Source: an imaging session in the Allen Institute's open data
# Excitatory cells that fire in the grey between familiar pictures

In the visual cortex of this mouse, almost a quarter of the recorded excitatory neurons became active after a picture had gone. Many were choosy about which picture it had been. Some fired briefly and faded, while others climbed until the next picture cut them off.

The mouse knew these pictures from 32 earlier sessions, but this was the first day on which a picture sometimes failed to appear. One cell in nine responded to these omissions, which could easily be read as surprise. The timing suggests something simpler: most were doing what they did in ordinary intervals, and for once nothing stopped them. Activity in the grey carried a trace of the last picture for about a second, doubled during the hour, and nearly vanished when the mouse stopped to drink.

## The circuit and the experiment

The primary visual cortex (V1) receives signals from the eye through the thalamus, chiefly in layer 4, and passes them up to layers 2 and 3. These feed the neighbouring lateromedial area (LM), which also projects back. Inhibitory neurons regulate each stage. Among them, somatostatin cells inhibit excitatory cells, and VIP cells inhibit somatostatin cells, so that VIP activity can release excitatory cells from inhibition.

Only excitatory neurons were visible here, through the calcium indicator GCaMP6f. They were imaged about 11 times a second at four depths in each area, from 73 to 359 µm, roughly the top of layer 2 to layer 4. Of 578 outlined cell bodies and processes, many appeared to be the same neuron seen twice, usually at two depths. Counting these once leaves 456 cells, 287 in V1 and 169 in LM. Responses are given in standard deviations (SD) of each cell's own fluorescence during the task.

The mouse, a five-month-old male, was head-fixed and free to run. One of eight natural pictures appeared for 0.25 s, followed by 0.5 s of grey, and repeated until another took its place. Licking at the change earned water. On 194 occasions a repeat was omitted, stretching the grey to 1.25 s. Five minutes of grey preceded and followed the hour-long task, and a 30 s film was then shown ten times.

For 44 minutes the mouse worked, detecting 119 of 182 changes and licking on only 1 of 23 catch trials without a change, although premature licks cut short 310 of its 520 trials. Then it quit and missed all the remaining 96 changes. It was not drowsy: its running speed doubled from about 10 to 19 cm/s and its pupil was 17% wider.

## Some cells report the picture, and others its aftermath

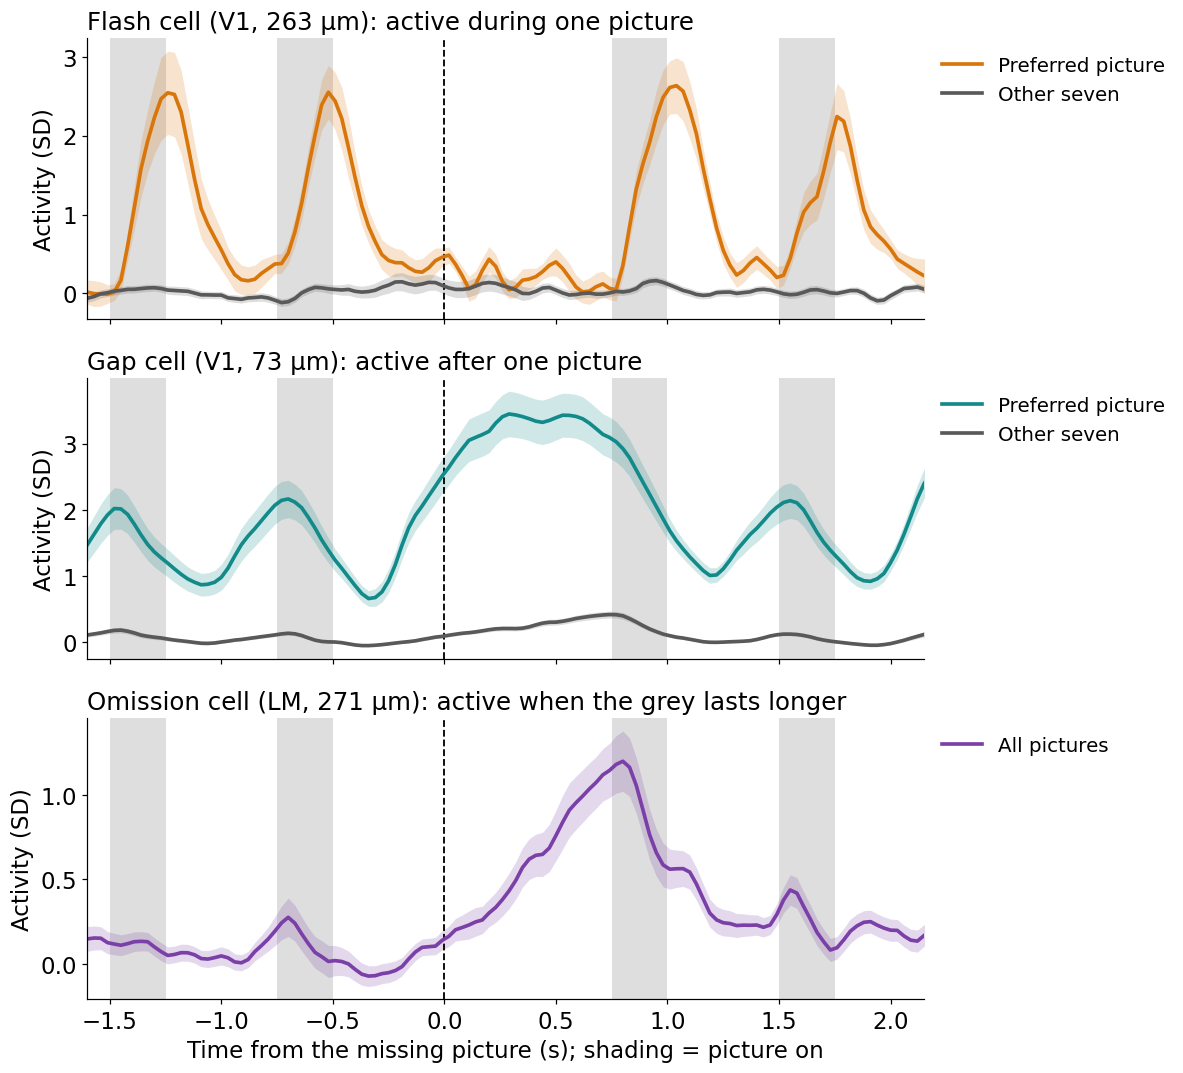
The figure shows three unusually clear examples around an omission; coloured bands and bars are standard errors throughout. The first is the familiar kind, a flash cell. There were 189 of these (41%), whose activity rose reliably by at least 0.2 SD during one or more pictures. They typically peaked 0.28 s after the picture appeared, and 100 of them responded to just one of the eight.

The second is a gap cell. There were 75 of these (16%), which rose by the same margin during the ordinary grey interval; other time windows give about 60 to 100. The earliest quarter peaked within 0.35 s of the picture's disappearance, and the typical gap cell at about the time the next was due. Unlike the example, about six in ten then declined even if the screen stayed grey. Gap cells were nearly as selective as flash cells. Thirty-six responded after only one picture, and 58 of the 75 preferred the same picture in two independent halves of the trials. Only 11 were also flash cells, a separation that the definitions partly favour.

These cells add new activity to the grey. Calcium lingers after spikes, so a fading picture response could mimic a memory, but inferred spiking helps to separate the two. During a picture, spiking in cells that responded only to flashes identified it 84% of the time, against a chance level of 12.5%. In the later part of the grey they managed 26%, while gap cells reached 61%.

A likely mechanism is rebound. A picture that inhibits a cell, or adapts the inputs opposing it, leaves the cell primed to fire when the screen returns to grey. The rebound could arise in the cortex or be inherited from the retina and thalamus, like an afterimage. Its selectivity could simply reflect whether a bright or dark patch had covered the cell's receptive field. This recording cannot distinguish these possibilities.

## The omission response begins before anything is missing

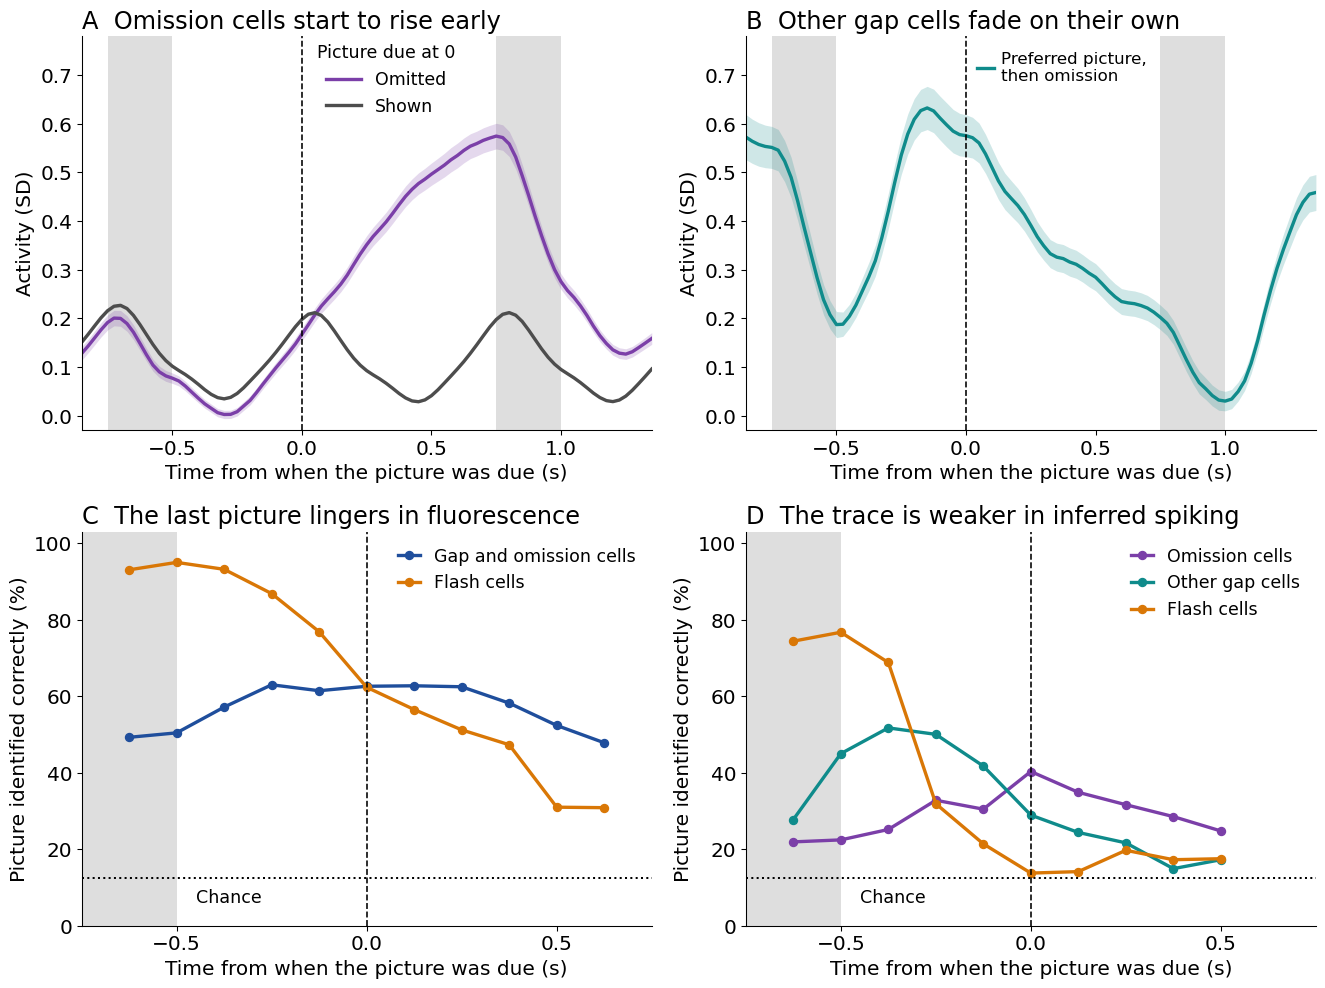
Fifty-three cells (12%) were reliably more active late in an omission than at the same point in the preceding cycle. Twenty-five of these omission cells were also gap cells, and only seven were flash cells. Gap and omission cells together numbered 103. The median omission response was 0.35 SD, a rise of about 4% in fluorescence, and the largest was 1.9 SD. The other two thirds of the gap cells faded during an omission, on average from 0.6 to 0.2 SD (panel B).

The omission response belonged to the cells themselves, since it exceeded that of the surrounding mesh of axons and dendrites. All 46 cells picked out on half of the omissions also rose in the other half, and sham omission times picked out none. Running speed did not change on average during an omission, and the brain moved sideways by less than half a micrometre.

A cell that signals a broken prediction should change course when the prediction fails. Taken together, these cells did not (panel A). They started to rise about 0.2 s after the previous picture ended, which is 0.3 s before the next was due, and climbed at about 0.7 SD per second both just before and just after the due time. An arriving picture turned them round at about 0.2 SD. Without one they continued to about 0.6 SD, and fell when the pictures resumed. Forty-one of the 53 cells showed the early rise, at least weakly, in ordinary intervals.

The straight ramp is, however, an average of two shapes. Across the due time V1 cells slowed from about 0.8 to 0.6 SD per second, while LM cells steepened from about 0.6 to 0.85. The LM response may simply be slower, but a true timing signal there cannot be excluded.

The cells were not just returning to their resting level on a blank screen. Among 32 cells identified while the mouse was still working, inferred spiking during later omissions was a median 5.6 times that during the final five minutes of grey, or 4.6 times at matched running speed. The typical flash cell dropped to a quarter of its task activity in the final grey. Omission cells kept their task average.

The pattern fits a slow overshoot after each picture, which the task's rhythm normally interrupts. Electrical recordings in this task likewise found that visual cortical firing ramps straight through the omitted picture (Nitzan and Buzsáki, 2025, Science Advances). VIP cells ramp between familiar pictures and further during omissions, whereas such ramps were reported to be rare in excitatory cells (Garrett and colleagues, 2020, eLife). Here a sizeable excitatory minority had the VIP-like time course. They may be released by VIP cells, or they may help to drive them.

## The grey holds a fading trace of the last picture

The picture's identity could be read out throughout an omission (panel C). One second after it had gone, the fluorescence of gap and omission cells with no flash response identified it on about half of held-out trials. Twice as many pure flash cells managed 30 to 40%. Running, pupil size and eye position together gave 13%, no better than chance.

Much of this late trace was probably lingering calcium. In inferred spiking (panel D), the gap cells that faded were most informative within a quarter of a second of the picture's end, at about 50%, and had fallen to 17% by one second, no better than flash cells. Omission cells held the trace longest, peaking at 40% around the due time and keeping 25% at one second. There was no sign that flash cells replayed the expected picture: their usual pattern did not revive when it was due.

Activity in the grey therefore seems to have two overlapping parts. One is brief and specific to the last picture. The other builds with time and is broader, but not indifferent: omission cells gave 0.7 SD after their best picture and 0.3 SD after their worst, and between a tenth and a third showed a clear preference, depending on the test. Much of the trace rested on a minority, since without the 20 most informative cells, accuracy late in the omission fell from 49% to 27%. A plausible guess is that a selective rebound rides on a general release from inhibition. Whether the mouse uses this trace to compare pictures is unknown.

## Picture responses thin out towards the surface, but gap responses hardly do

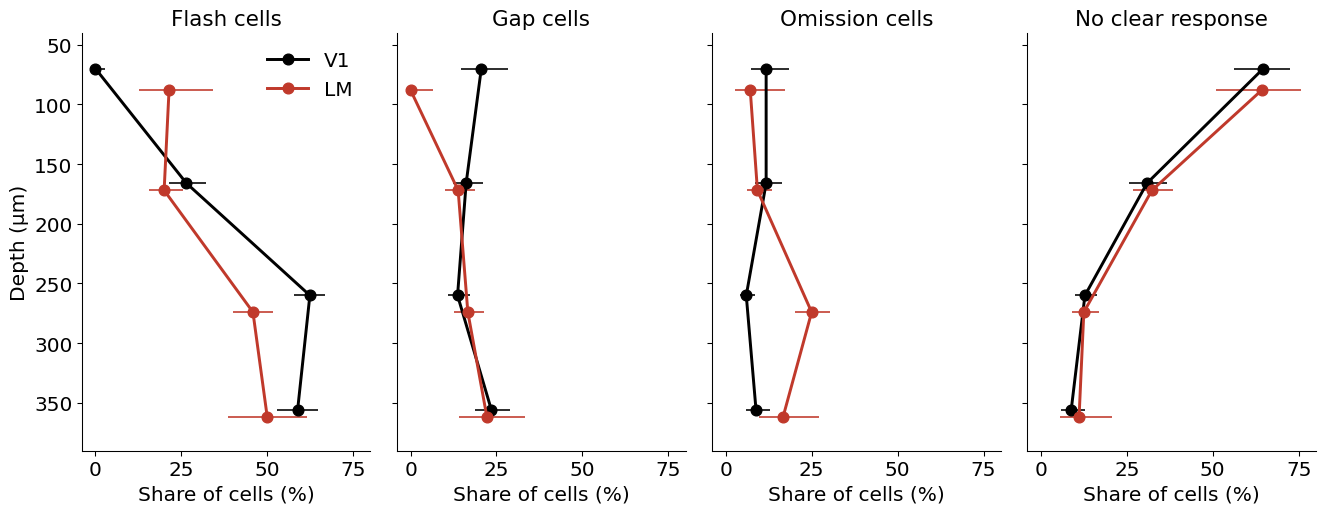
For flash cells, depth mattered more than area. In V1 they made up 59% of cells at 359 µm, 62% at 263 µm and 26% at 169 µm. At 73 µm there were none among 34 cells, although four had responses too small to qualify. LM had a gentler gradient, from about half of the deeper cells to a fifth of the upper ones. Signal quality does not explain this. Among cells with the clearest signals in both areas, 58% in the deeper planes were flash cells, against 23% in the upper planes.

Gap cells showed little such gradient, forming 15% of the upper cells and 17% of the deeper ones. At the top of V1, seven cells responded clearly after pictures, and spiking in that plane identified the picture better in the grey (37%) than while it was on screen (27%). The small uppermost LM sample did not follow suit: its 14 cells included three flash cells and no gap cells.

Omission cells were commonest in LM at 271 µm, where they made up 18 of 72 cells (25%), against 9% elsewhere. Among cells with clear responses, those in LM reached half their peak later than those in V1, 0.21 s against 0.10 s after the due time. That order gives no support to the idea that LM sends the signal back to V1, though each depth was sampled by only one field.

In all, 105 cells (23%) responded clearly to nothing shown, including the film. They made up 40% of the upper cells and 12% of the deeper ones. Most had weak signals, and fewer than a third remain if any statistically detectable response counts. Many other cells just needed a different stimulus: the film drove 74 of the 179 cells that the task left unmoved.

Responsiveness to gratings is also known to increase with depth in mouse V1 (O'Herron and colleagues, 2020, eNeuro). One possible reason is that deeper cells lie closer to the thalamic input, while upper cells are more selective and more strongly restrained by inhibition.

Sideways distance mattered little. Trial-to-trial fluctuations were correlated at 0.024 for cells 20 to 50 µm apart, 0.015 beyond 200 µm and 0.011 between areas. Neighbours did not share picture preferences significantly more than distant cells, and omission cells were not clustered within a plane.

## Activity in the grey grows with running and with time

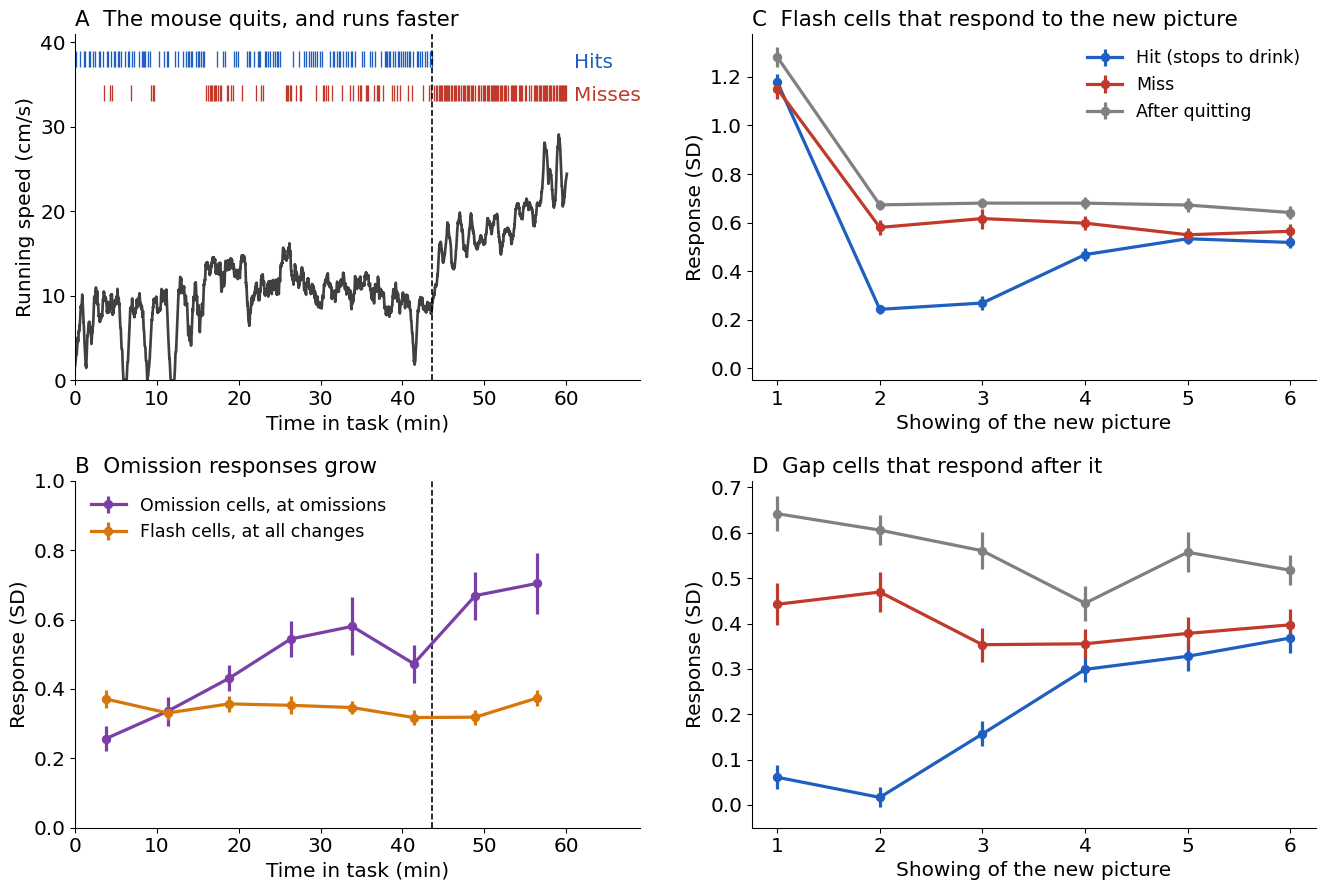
The first ten omissions this mouse ever saw in the task already produced a response, averaging 0.24 SD. It did not habituate. It grew from 0.30 SD in the first quarter of an hour to 0.66 SD after the mouse quit (the dashed line in panels A and B). Twenty-one omission cells increased significantly with time and one decreased.

Running accounted for part of this. Omissions evoked 0.55 SD when the mouse ran and 0.20 SD when it was still, which was usually early in the session and while it licked. But at broadly similar speeds and without licking, the response still grew from 0.39 to 0.65 SD. Pupil size explained nothing further.

The growth need not mean that the cortex was learning about omissions, because gap cells doubled their response in ordinary intervals too. It was also largely confined to the deeper planes, where omission responses rose from 0.27 to 0.71 SD, against 0.33 to 0.38 SD in the upper ones. The deeper planes brightened by up to a tenth, and their flash cells' responses to repeats grew by more than half, so a slow shift of focus may have contributed. Against that, the flash cells' average response to a change was 0.35 SD both early and late, and omission responses also grow in electrical recordings (Nitzan and Buzsáki, 2025). The cause remains open.

Running is known to enhance the responses of VIP cells and layer 2/3 excitatory cells to faint gratings (Millman and colleagues, 2020, eLife). The same circuit might boost activity on a blank screen. In keeping with a shared influence, omission responses in V1 and LM fluctuated together, with a correlation of 0.30 beyond what picture, time and measured behaviour explained.

## The change signal ignores the decision, but what follows is quieter during drinking

Flash cells responded about twice as strongly to a new picture as to its repeats. Almost all the decline came in one step: on missed changes, cells tuned to the new picture fell from 1.15 to 0.58 SD at the second showing and then held steady (panel C). Adaptation specific to each picture, for instance depression of recently used synapses, would produce such a change signal.

That signal was much the same whatever the mouse did. It measured 1.18 SD on hits, 1.15 SD on misses and 1.28 SD after quitting. The population ranked a change above a repeat 95% of the time on hits, and 92% both on misses and after quitting. The failures to respond therefore probably arose downstream of these cells. Indeed, while still working, the mouse slowed from 13 to 7 cm/s even at changes it missed.

Hits and misses diverged a fraction of a second later, as the mouse stopped to drink. Gap cells gave about 0.1 SD or less in the first two grey intervals after a hit, against 0.44 and 0.47 SD after a miss (panel D). Flash cells were also damped, to 0.24 against 0.58 SD at the second showing. Both recovered within about three seconds.

Gap cells were thus almost silenced while flash cells kept about two fifths of their response. Loss of the drive that accompanies running is the simplest explanation, since both groups also lost about half or more of their response during stops without licking. However, stopping, licking, reward, a narrowing pupil and small shifts of the eye and brain all came together after a hit, and their effects cannot be separated.

## A longer wait makes an old picture look partly new

The mouse almost never licked during an omission, doing so on 1 of 54 occasions when it was working and had not recently licked. But when the same picture returned, it licked on 23 of 62 occasions (37%), against 7% for ordinary repeats. Those licks came after 0.55 s, close to its 0.51 s for real changes.

Flash cells offer a possible reason. After the longer grey, their average response rose from 0.16 to 0.22 SD, compared with 0.36 SD for a true change. The extra 0.75 s had undone a quarter to a third of their adaptation. An animal that licks whenever the visual response is unusually large would sometimes be fooled by this.

One result goes against that account. Flash cells responded equally, at 0.20 SD, whether or not the mouse licked at the returning picture, and omission cells did not predict the lick either. Partial recovery may make the error more likely, but these cells did not reveal when it would happen.

## What this session suggests

In this one mouse, excitatory activity passed from one set of cells to another as each picture came and went. Flash cells, concentrated deeper in the cortex, signalled a new picture whether or not the animal acted on it. Gap and omission cells, scattered through the layers, reflected what had just ended, some briefly and some with a slow climb. Both sets were much weaker when the animal stood still. Rebound and release from inhibition could explain the activity in the grey without any prediction of the next picture. Varying the length of the grey while recording or silencing VIP cells would test that guess.

